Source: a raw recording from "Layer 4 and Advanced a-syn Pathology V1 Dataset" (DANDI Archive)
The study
Alpha-synuclein preformed fibrils, which seed Lewy-like aggregates, were injected into mouse primary visual cortex (V1). Neuronal calcium was then imaged there in vivo, in layer 4 (Scnn1a-Cre:GCaMP8s mice, 3-6 months after injection) and at an advanced stage (Thy1-jRGECO1a mice, 11-13 months).

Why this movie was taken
It is one of many recordings, a spontaneous activity run (session 3mpi-spont04) in live mouse 1001, 3 months after injection. The file does not say whether this mouse got fibrils or was a control. Two-photon imaging of GCaMP8s, mainly in layer 4 excitatory neurons; it brightens when they fire and does not label aggregates. Left: fluorescence, fixed contrast. Right: same field, dF/F above each pixel's 30th percentile in this clip, black 0% to white +117%; fine speckle is noise and embossed edges are tissue motion. Recorded at 10 Hz; raw frames 741-1340 of 3000, 4 averaged per frame, so 150 frames 0.4 s apart, 0 to 59.6 s of clip time. Frames were rigidly aligned (up to 3 px) and smoothed; brief events are blurred. Bleaching is not corrected. Spatial scale and depth are not given; the picture may be rotated or mirrored.

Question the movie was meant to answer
Which cells, if any, change in calcium signal without a recorded visual stimulus, when, and are any changes separate or shared across the field?

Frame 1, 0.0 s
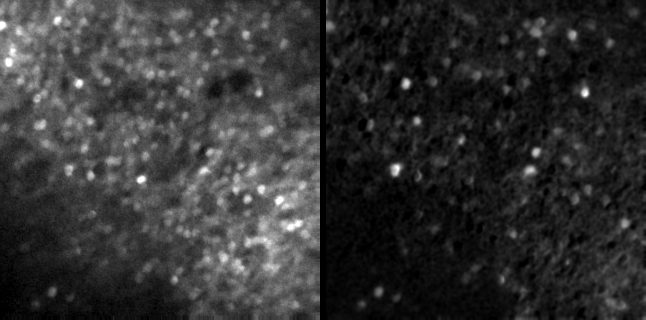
Layer 4 excitatory neurons of primary visual cortex fill this field, packed as small round cell bodies in a haze of their own dendrites and axons. These cells normally receive visual input from the thalamus, excite one another locally and pass activity to other layers, while inhibitory interneurons, probably unlabelled here, restrain them. Each burst of spikes opens voltage-gated calcium channels; the calcium binds GCaMP8s, which brightens quickly and dims as calcium is pumped out. Without a recorded stimulus, activity should reflect ongoing thalamic and cortical drive and the animal's arousal. In other work, alpha-synuclein aggregates disturb synapses and excitability, but this mouse's treatment is unknown and aggregates are unlabelled.

At the start, the network is sparsely active: roughly ten somata stand well above their own baselines, scattered among many neurons near rest, with a few neighbours weakly raised. Cells that are bright only in raw fluorescence may simply hold more indicator or sit at higher resting calcium. The active cells form no obvious single cluster, although one frame cannot show whether they fired together or are decaying from separate earlier bursts. Crescent-edged cells probably reflect slight tissue movement rather than firing. The dark gaps in the raw signal are probably blood vessels, which exclude the indicator or shadow the tissue beneath.

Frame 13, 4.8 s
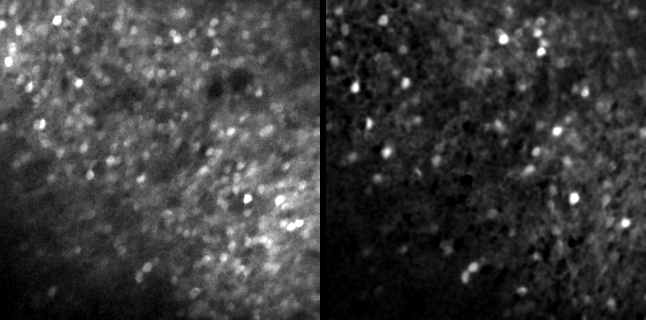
The layer 4 network moves from a quiet spell into a partly shared bout of activity, recruiting a scattered subset of neurons. Several early cells fade within a second or two, and the whole field is dimmest at 1.6 s; a small focal shift could add to that dip. Between about 2.4 and 3.2 s, separated somata rise strongly while the neuropil haze brightens around many that stay dark, suggesting that input and local axons and dendrites become active together while only some neurons fire strongly.

Recruitment is staggered: a touching pair of cells is up by 0.8 s, others climb at 2.4 s, and still others peak at 3.2 to 4.0 s. One early cell dims and then reactivates with the bout. Many stay bright through 4.8 s, longer than GCaMP8s usually takes to decay after a brief burst, so they are probably firing repeatedly. A shared drive, such as arousal or thalamic input, could explain this, but neither was recorded here.

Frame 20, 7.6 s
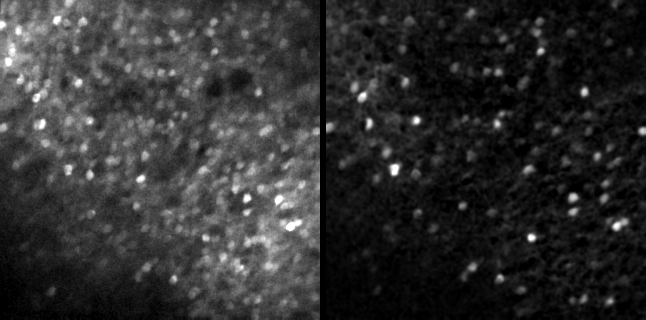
The layer 4 network hands activity from one subset of neurons to another before the shared bout wanes. Several cells that were strong at 4.8 s dim steadily, consistent with firing that slows or stops while calcium is cleared. A second group appears between 5.6 and 6.4 s, including a cell at the field's edge and a neighbour of one long-active soma, so more somata are raised around 6.0 s than at 4.8 s. The neuropil dips at 5.6 to 6.0 s, returns by 6.4 s to about its 4.8 s level, then falls after 6.8 s to its lowest of this interval by 7.6 s. Shared drive therefore seems to come in two waves, and only the second ends the bout.

Even at 7.6 s, a few separated somata light up within a single 0.4 s step, with matching rises in raw signal, so firing in individual cells does not require a field-wide rise; a small tissue shift in that step makes their exact onset less sure. Within one touching pair, the second cell brightens as the first fades, so proximity does not ensure synchrony. Weaker common drive with different local inputs, plus adaptation or inhibition of earlier cells, could produce this turnover, but none was measured.

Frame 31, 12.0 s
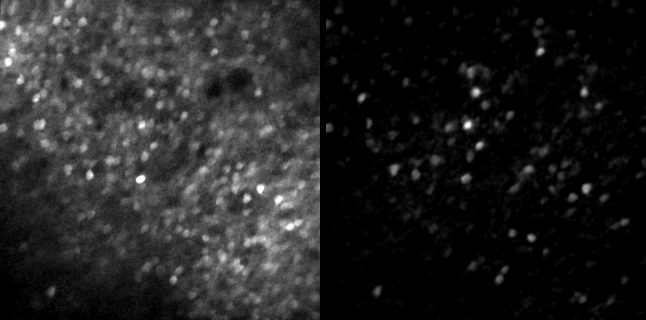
Layer 4 activity shifts again, and this time several newly active neurons lie near one another. From 8.8 s one central soma climbs over about two seconds and stays bright. A neighbour above it follows by 10.0 s, strengthening further by 11.2 s, and one below it by 10.4 s, while a diffuse patch nearby, probably neuropil or out-of-focus somata, also brightens. This staggered build-up fits shared local input or recurrent excitation. It is not purely local, because neuropil across the whole field swells briefly around 10.0 s, which suggests a weak shared drive at the same time. Meanwhile a soma that peaked at 8.4 s fades over the next two seconds, consistent with slowing spiking and calcium clearance.

The central blackout at 8.0 to 8.4 s mixes two things. Even constantly bright somata dim in the raw signal and return by 9.2 s, so tissue moved out of focus; but the diffuse haze there also falls, which blurring alone would not produce, so local axons and dendrites probably fell quiet too. By 12.0 s the neuropil has darkened while the recruited somata remain bright, so their calcium outlasts the field-wide signal, perhaps through continued firing.

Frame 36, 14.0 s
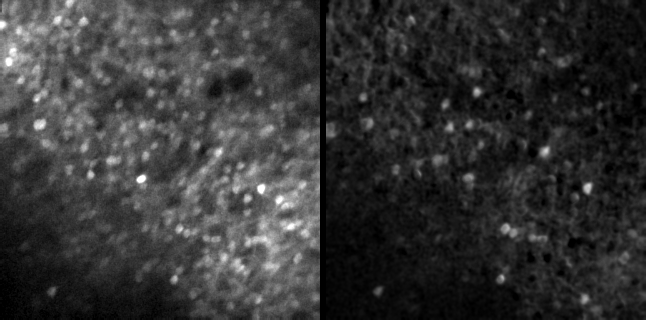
The layer 4 network swings from activity concentrated in scattered neurons toward a broad rise in neuropil signal, while the central group winds down. Its brightest soma fades step by step, losing about a third of its signal by 12.8 s and half by 13.2 s, but the neighbour above stays strong through 13.2 s before weakening. Their separate decays suggest that each cell's own spiking, not just a shared signal, sets how long its calcium stays high.

Another soma climbs from weak at 12.0 s to bright by 12.8 s and stays up, and a second one nearby remains active throughout, probably through repeated firing.

The neuropil brightens unevenly after 12.0 s and most clearly at 14.0 s, leaving some somata as dark holes: local axons and dendrites probably gain calcium while those cells stay near rest. Some of this rise may be a focal shift, since embossed edges appear at the same time. The row of paired somata that appears at 14.0 s is therefore uncertain as new firing; movement could have doubled or displaced cells already seen there.

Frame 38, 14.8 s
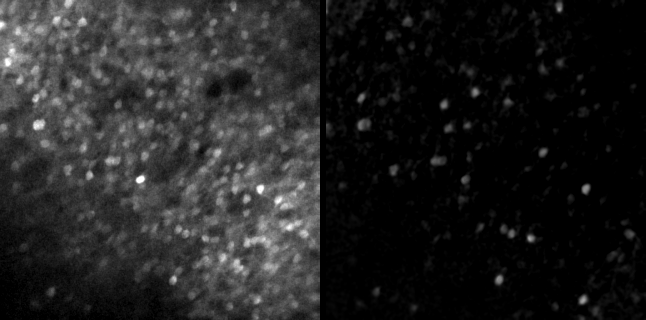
The shared layer 4 signal collapses while a scattered set of neurons keeps its calcium high. The neuropil rise at 14.0 s is mostly gone by 14.4 s and nearly absent by 14.8 s, yet many somata still stand out. That speed fits a brief volley in local axons and dendrites followed by calcium clearance, although recovery from the tissue movement seen at 14.0 s probably contributes.

Individual cells then diverge: one previously strong soma fades steadily and its bright neighbour more slowly, while another, beside the touching pair, brightens by 14.4 s and stays up. A soma at the field's top edge appears by 14.8 s, when the background is lowest, so its rise is probably its own firing, or a small shift into view.

The row questioned at 14.0 s now partly resolves: the touching pair persists as two real cells, with one dimming, whereas the smeared signal beside them settles into a single soma, so movement probably distorted it.

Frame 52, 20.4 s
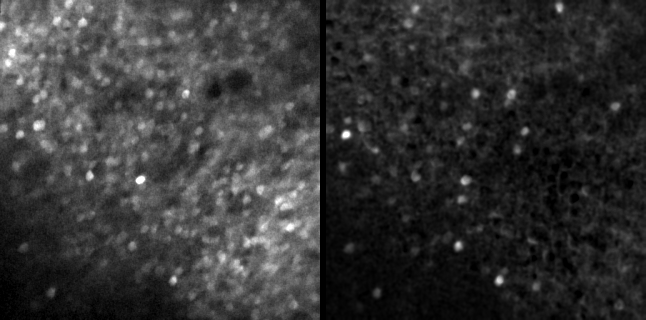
The layer 4 network passes through a quiet spell of about two seconds, then enters another partly shared bout with a different mix of active neurons. From 15.6 to 17.6 s the neuropil stays near baseline and most earlier somata dim, including the touching pair, consistent with reduced firing and calcium clearance. The lull is not total silence: one central soma strengthens by 16.8 s, and a few others stay weakly raised.

Recovery is staggered. A soma below the central group emerges at 17.6 s and is bright by 18.4 s, while a cell at the field's edge goes from undetectable at 17.6 s to among the brightest by 19.6 s, probably a strong burst or sustained firing. Another that had faded during the lull reactivates by 20.4 s. Neuropil signal returns at 18.4 s, ebbs, then spreads broadly at 20.4 s, so some somata rose before its peak. Returning common drive could explain this, but softer raw somata at 20.4 s suggest that a focal shift adds to the haze and dark holes.

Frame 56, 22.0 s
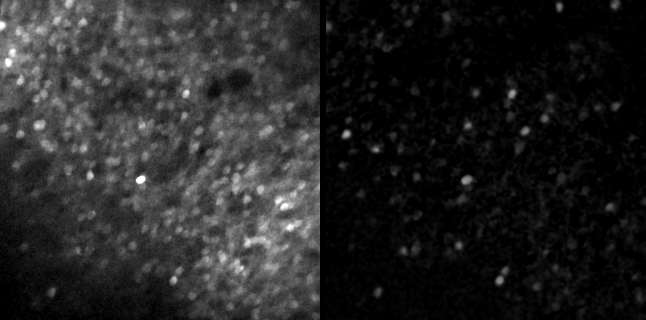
The shared layer 4 bout ends here, while a partly changed set of neurons holds elevated calcium. The neuropil stays raised through 21.6 s, weakening on the way, then drops to near baseline at 22.0 s. Tissue movement softens the raw somata through 21.2 s, but they are sharp again by 21.6 s, before the drop, so the final fall most likely reports quieting of local axons and dendrites rather than a change of focus.

Several somata that were strong at 20.4 s, including the brightest near the field's edge, dim gradually, as expected when firing slows and calcium is cleared. A central soma that is very bright even in the raw signal also stays raised, but a cell this bright changes with small focal shifts, so continued spiking is not established; its brief crescent shape at 20.8 to 21.2 s reflects movement.

Other cells rise as the haze declines: a soma close to the fading edge cell peaks near 21.6 s, and a pair farther away appears then and persists. Another soma emerges only at 22.0 s. These late rises suggest that local or cell-specific input still recruits neurons as common drive weakens, although some cells may simply have moved back into focus.

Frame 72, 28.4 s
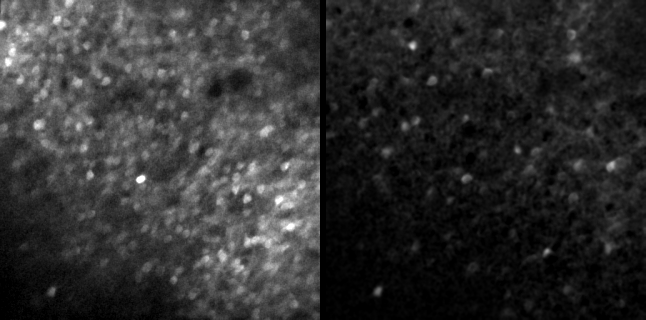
The layer 4 network sinks into a lull, then lifts twice to about the same level, at 24.8 to 25.6 s and at 28.0 to 28.4 s, with a still deeper lull between. Through 24.0 s the neuropil falls to baseline and most previously active somata fade, including the bright pair above the central soma, consistent with slowing firing and calcium clearance. The central soma stays raised, but it is very bright even at rest, so slight differences in focus could hold it above its baseline without continued spiking.

A previously dark soma rises with the first lift from 24.4 s and becomes the field's brightest at 25.2 s. The neuropil collapses within one 0.4 s step at 26.0 s, whereas this soma fades over about two seconds, nearly vanishing by 27.2 s, and reactivates with the second lift: two separate episodes that fit intermittent shared input, such as thalamic drive or arousal. Recruitment is not uniform, because one soma near the field's edge is already up at 27.2 s, before the second lift. The tissue holds still throughout, so these lifts and falls are better taken as calcium changes than as movement.

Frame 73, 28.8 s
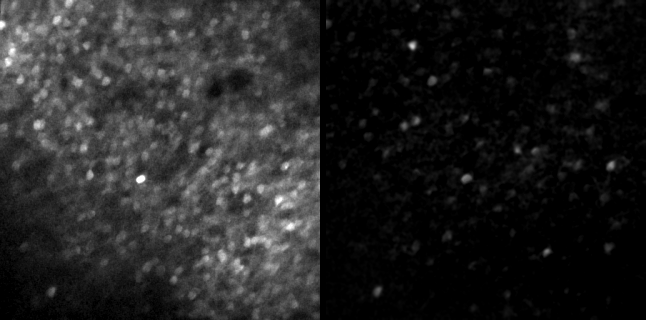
The shared layer 4 signal drops away within one 0.4 s step, while scattered neurons keep their calcium high. The neuropil haze present at 28.4 s loses about two thirds of its strength, but several widely separated somata remain clear, dimming only slightly or even strengthening. Their calcium therefore outlasts the shared signal, either because they are still firing or because a stronger burst takes longer to clear.

The collapse helps sort the cells left faint at 28.4 s. A compact soma near the field's edge persists, while the broad profile touching it nearly disappears. A ring-shaped cell and a crescent-edged one also fade sharply, so much of their signal probably came from the neuropil around them. A diffuse patch survives, perhaps an active soma just out of focus. The tissue does not move and focus does not change across this step, so the drop fits axons and dendrites across the field falling quiet together. That common timing suggests a shared drive that ended, although nothing here identifies it.

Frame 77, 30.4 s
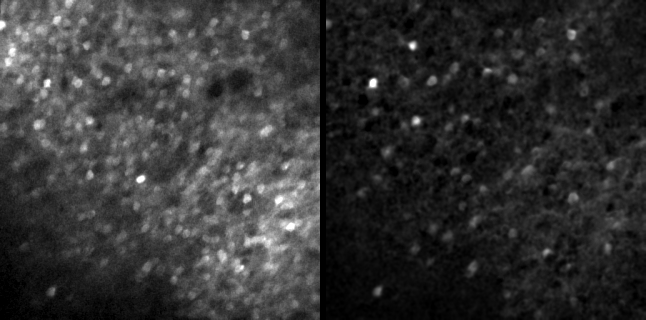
The layer 4 network stays quiet for about a second, then enters another partly shared bout. Neuropil remains near baseline through 29.6 s, lifts slightly at 30.0 s and spreads broadly by 30.4 s, leaving many resting somata as dark holes. Raw somata remain distinct and in place as the haze rises, so a true calcium increase in local axons and dendrites is the better explanation.

Recruitment again begins before the shared peak. One soma, faint at 28.8 s, strengthens from 29.6 to 30.4 s; another, barely above baseline at 29.6 s, stands out at 30.0 s and becomes the field's brightest, probably through a burst of spikes. A distant soma brightens over the same steps, fitting common drive reaching selected cells. The brightest soma of the 28.4 s rise stays strong throughout, so part of the earlier set is carried into this bout.

The central soma sinks toward the level of the haze as the neuropil rises. Its raw signal stays at the top of the display range throughout, so it rests very bright, perhaps with more indicator or higher resting calcium; its small change above baseline cannot be read securely as a change in firing.

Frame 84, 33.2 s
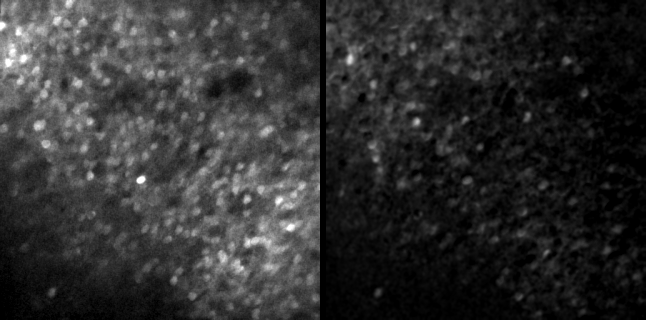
The layer 4 network sustains its shared bout for more than two seconds, then winds down unevenly. Neuropil calcium eases at 30.8 s, rises again from 31.2 s to a peak at 32.0 s and fades after 32.8 s, suggesting at least two waves of input or recurrent activity rather than one volley. The strongest soma stays near its peak through 31.2 s, longer than one brief burst should last, then dims steadily to about a third by 33.2 s, consistent with repeated firing that stops.

Other neurons join late. One soma climbs at 30.8 s and peaks near 31.2 s, while a neighbour is bright by 32.0 s; both fade over the next second, so recruitment remains staggered. Another soma stays raised throughout, probably through continued spiking.

By 33.2 s the neuropil is darkest on one side but still raised on the other, where a bright soma and a short row of cells emerge. The haze itself is uneven, so the quieting is probably regional. The set of resting somata in the raw signal also changes at 32.8 to 33.2 s, as a shift to a slightly different depth would produce, so part of the apparent handover between cells is probably a change in which cells are in view.

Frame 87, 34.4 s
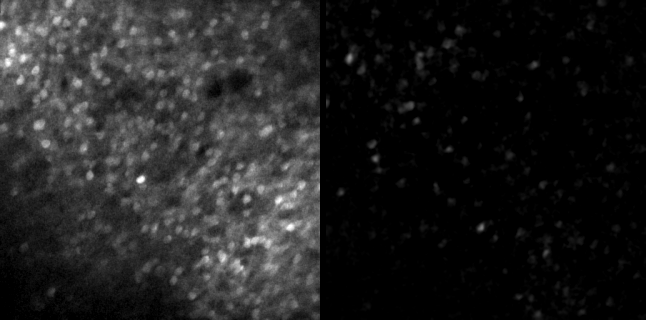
The layer 4 network drops out of its shared bout into a lull, while a few neurons keep calcium above their own baselines. Neuropil calcium ebbs through 34.0 s, lasting longest on the side where it was still raised, then falls almost to baseline across the whole field by 34.4 s. Raw somata stay distinct, so defocus is a weak explanation, and the drop fits axons and dendrites falling quiet together as calcium clears. Active somata dim in the same step, partly because they lose the surrounding haze.

Before that, individual cells follow separate courses. One soma fades steadily from 33.2 s while its close neighbour brightens to 34.0 s. Another, far from them, emerges at 33.6 s and is among the brightest by 34.0 s, probably after its own burst as shared drive wanes. The bright soma near the field's edge holds until 34.0 s.

The short row that emerged at 33.2 s persists and stands out more clearly as the haze falls. That does not settle whether those cells are firing, because the imaged depth also remains changed through this interval, and cells newly in view would persist in the same way.

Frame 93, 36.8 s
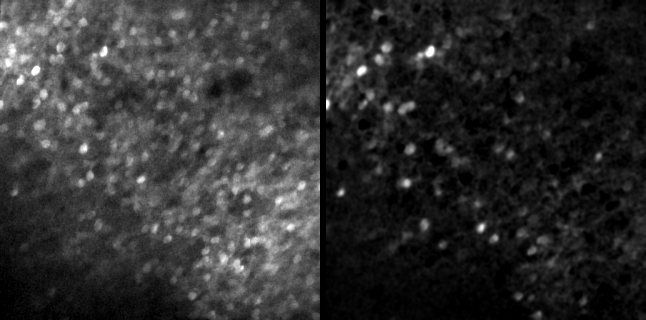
The layer 4 network sinks to near silence at 35.2 s, then enters a new shared bout that starts regionally. In the lull the neuropil is at baseline and only a few somata stay weakly raised, including a touching pair, so their calcium outlasts the shared signal. Several somata lift faintly at 35.6 s, before any clear haze. At 36.0 s the neuropil has risen by about a fifth in the corner with most of the recruited cells but by less than a tenth on the far side, which catches up over the next 0.4 to 0.8 s. Successive frames match closely over these steps, so sudden movement is a weak explanation. The delay could reflect a spreading wave, since spontaneous population activity propagates across cortex in other recordings (PMC8632658), or separate regional inputs; 0.4 s steps cannot tell them apart.

Individual cells differ in timing. One soma jumps to among the brightest by 36.0 s and stays up, while another climbs in steps until 36.8 s; both also brighten in raw signal, favouring real firing. Two neighbours that faded during the lull are not clearly re-recruited, so membership changes between bouts.

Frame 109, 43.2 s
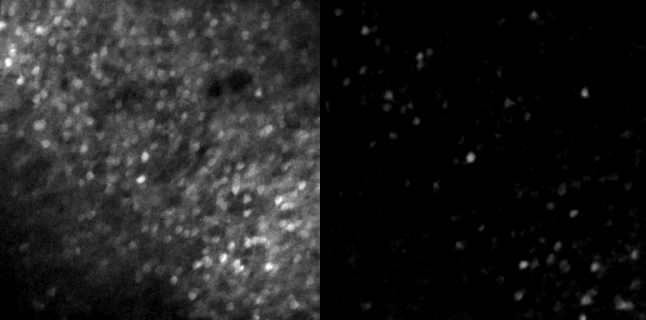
The layer 4 network carries its shared activity through three waves, changing membership between them, then falls nearly silent by 43.2 s. Neuropil calcium is broad at 38.0 s. By 38.8 s it has gone from much of the side that brightened first but lingers around the later-recruited neurons, while the tissue holds still from step to step, so the quieting is regional, as the onset was. One late-recruited soma at 38.0 s shows a tapering process, probably a dendrite loaded with calcium by spikes or strong input.

The second wave, at 39.6 to 40.8 s, brings a partly new set. A previously dark soma near the centre becomes one of the brightest, with a matching raw rise, while several first-wave cells have faded. In one touching pair, the brighter cell dims as its neighbour rises. Another soma peaks only around 41.2 s, as the haze wanes. A weaker third wave at 42.4 s is strongest among the densely labelled neurons and drains last from them, although movement at that step may add to it. At 43.2 s raw somata remain distinct, favouring real quieting; the few still raised are either still firing or clearing calcium. The plane drifts slowly through this interval, so some turnover may be cells entering or leaving focus.

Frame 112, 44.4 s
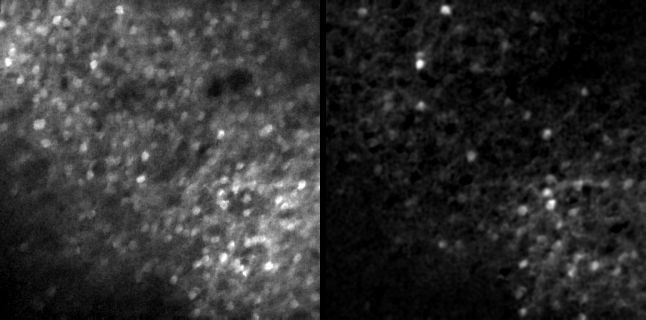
The layer 4 network stays near silent through 43.6 s, then ignites a new shared bout within two 0.4 s steps. Neuropil calcium rises first at 44.0 s, strongest among the densely labelled neurons on one side with fainter patches on the opposite side, then spreads more broadly by 44.4 s. Local axons and dendrites therefore appear to gain calcium before most somata peak, as expected if returning thalamic or recurrent input precedes strong spiking in selected cells.

Widely separated neurons then brighten together: one at the top edge, the lower cell of a touching pair, and two close neighbours within the stronger region. Matching rises in raw signal favour real bursts. Meanwhile the central soma from the last bout keeps dimming, so its calcium clears without obvious re-recruitment.

A thin bright band beside the close neighbours could be a dendrite or active neuropil; a sideways tissue shift at 44.4 s makes its shape, and part of the haze, uncertain.

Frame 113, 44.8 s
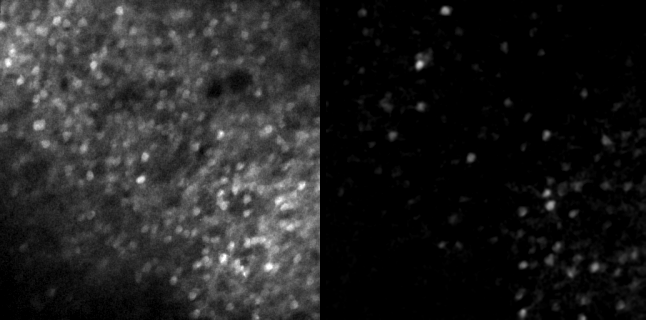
The shared layer 4 signal collapses almost as quickly as it ignited, leaving a scattered set of neurons with raised calcium. The neuropil haze of 44.4 s falls close to baseline over most of the field, but a faint residue remains among the densely labelled neurons where the bout was strongest. This fits a brief volley in local axons and dendrites that clears faster than calcium in strongly firing somata. Raw somata also look sharper, so recovery from the tissue shift probably exaggerates the drop.

The two close neighbours, the top-edge cell and the lower cell of the touching pair all persist, dimming modestly, which supports their being real bursts. A soma far from the dense region emerges as the haze falls, either firing late or returning to view.

The thin band questioned at 44.4 s breaks into separate, weakly raised somata, so it was probably neuropil and movement joining them rather than a single dendrite.

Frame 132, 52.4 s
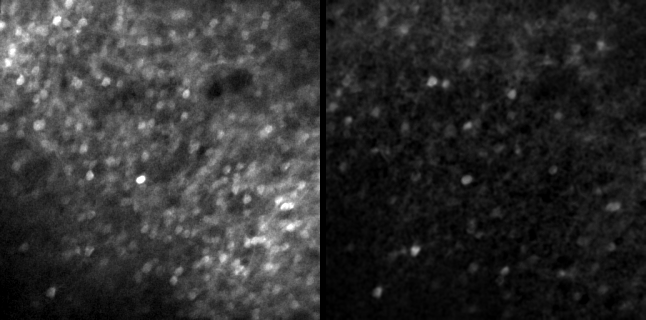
The layer 4 network falls almost silent, then passes through three brief field-wide rises before a stronger one. By 46.0 s the neuropil is at baseline and most cells of the last bout have faded, consistent with reduced firing and calcium clearance. The haze then lifts across the field at 47.6 s, 49.2 to 49.6 s and 50.8 s, dropping back within about a second each time, so shared drive returns in short pulses. Through them one soma above the centre stays raised to 52.4 s, as repeated spiking would allow. The very bright central soma also reappears, but it does so as the focal plane recovers from its drift, so its return is not clear evidence of firing.

Near the vessels, a weakly active soma fades as its touching neighbour brightens, making a brief elongated profile that resolves into mainly the neighbour by 50.0 s. Two close somata join then and strengthen by 52.4 s, while a distant soma climbs from about 50.0 s and another emerges only at 52.4 s.

The final neuropil rise builds from 52.0 s, reaches the whole field by 52.4 s and is no longer concentrated among the densely labelled neurons. The tissue holds still as it builds, which favours returning shared drive.

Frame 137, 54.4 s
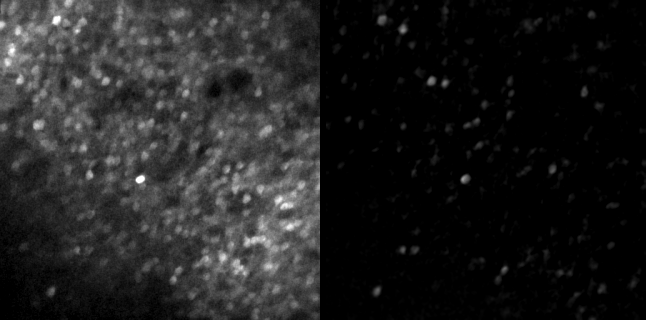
The layer 4 network holds its shared rise for over a second, then loses it almost completely in the last 0.4 s, while individual neurons keep changing places. Neuropil calcium is highest at 52.8 s, lingers through 53.6 s, eases at 54.0 s and is gone across the whole field by 54.4 s. Raw somata stay in place across that last step, so the loss fits axons and dendrites everywhere falling quiet together as calcium clears. Slightly distorted cell outlines at 53.6 to 54.0 s point to a small tissue shift, too early to explain it.

The two close somata stay raised, outlasting the haze, probably through continued spiking; so does the central soma, whose high resting brightness makes it less informative. Others diverge: a soma on the near side of the vessels fades after 53.2 s, whereas one just beyond them emerges at 53.6 s and is clear by 54.0 s, with a matching raw rise. In a touching pair, the stronger cell dims until its neighbour matches it. A top-edge soma also emerges by 54.0 s. These late risers probably receive separate local drive, although the faint elongated profiles left at 54.4 s are more likely displaced cells than new firing.

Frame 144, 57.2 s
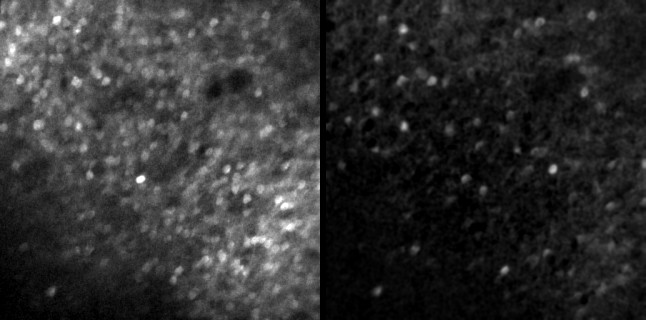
The layer 4 network rests for about a second and a half, then begins another shared rise with only partial reuse of the last active set. Neuropil calcium is lowest at 54.8 s. A weak, mottled lift at 55.2 to 55.6 s spreads over much of the field and is gone by 56.0 s; the tissue shifts in the same steps, so it is either an abortive volley or movement. From 56.4 to 57.2 s the haze builds and spreads broadly while the tissue holds still, suggesting returning common drive.

One soma, weakly raised through the lull, strengthens in steps from 55.2 s, becomes the field's brightest at 56.4 s and stays up, with a matching raw rise, as repeated spiking would produce. Another emerges at 56.0 s, before the haze, and strengthens with a matching raw rise. The soma just beyond the vessels fades, then reactivates by 57.2 s. Meanwhile the two close somata weaken late, so their firing has probably slowed even as shared drive returns. The very bright central soma eases a little too, which is weaker evidence because its signal also depends on focus.

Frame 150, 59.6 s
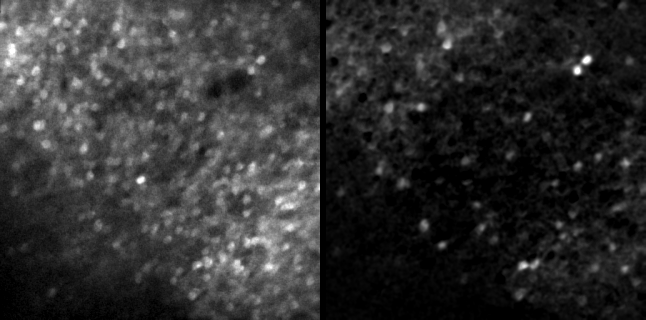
The layer 4 network completes its shared rise and lets it decay, while the set of neurons with raised calcium changes almost entirely. Neuropil calcium builds through 58.0 s and peaks around 58.4 s, strongest in the corner opposite the most densely labelled neurons, then ebbs by 59.2 s. The brightest soma at 57.2 s dims until it is lost in the haze by 58.4 s. Another stays strong through 58.0 s, then fades as a nearby soma emerges.

Many cells are exchanged at 58.0 to 58.4 s, and resting somata across the field change too, so a shift in focal plane probably explains part of the turnover and may exaggerate the haze.

The clearest late event is beyond the vessels. Two close somata are faint at 58.8 s; one surges at 59.2 s and its neighbour matches it by 59.6 s, with raw rises in both. Both cells were already visible but dim at 58.4 and 58.8 s, after the plane had shifted, so firing explains their surge better than focus. Their staggered bursts, after the haze has peaked, suggest local coupling or common input that outlasts the field-wide drive, again mixing shared and cell-specific activity.

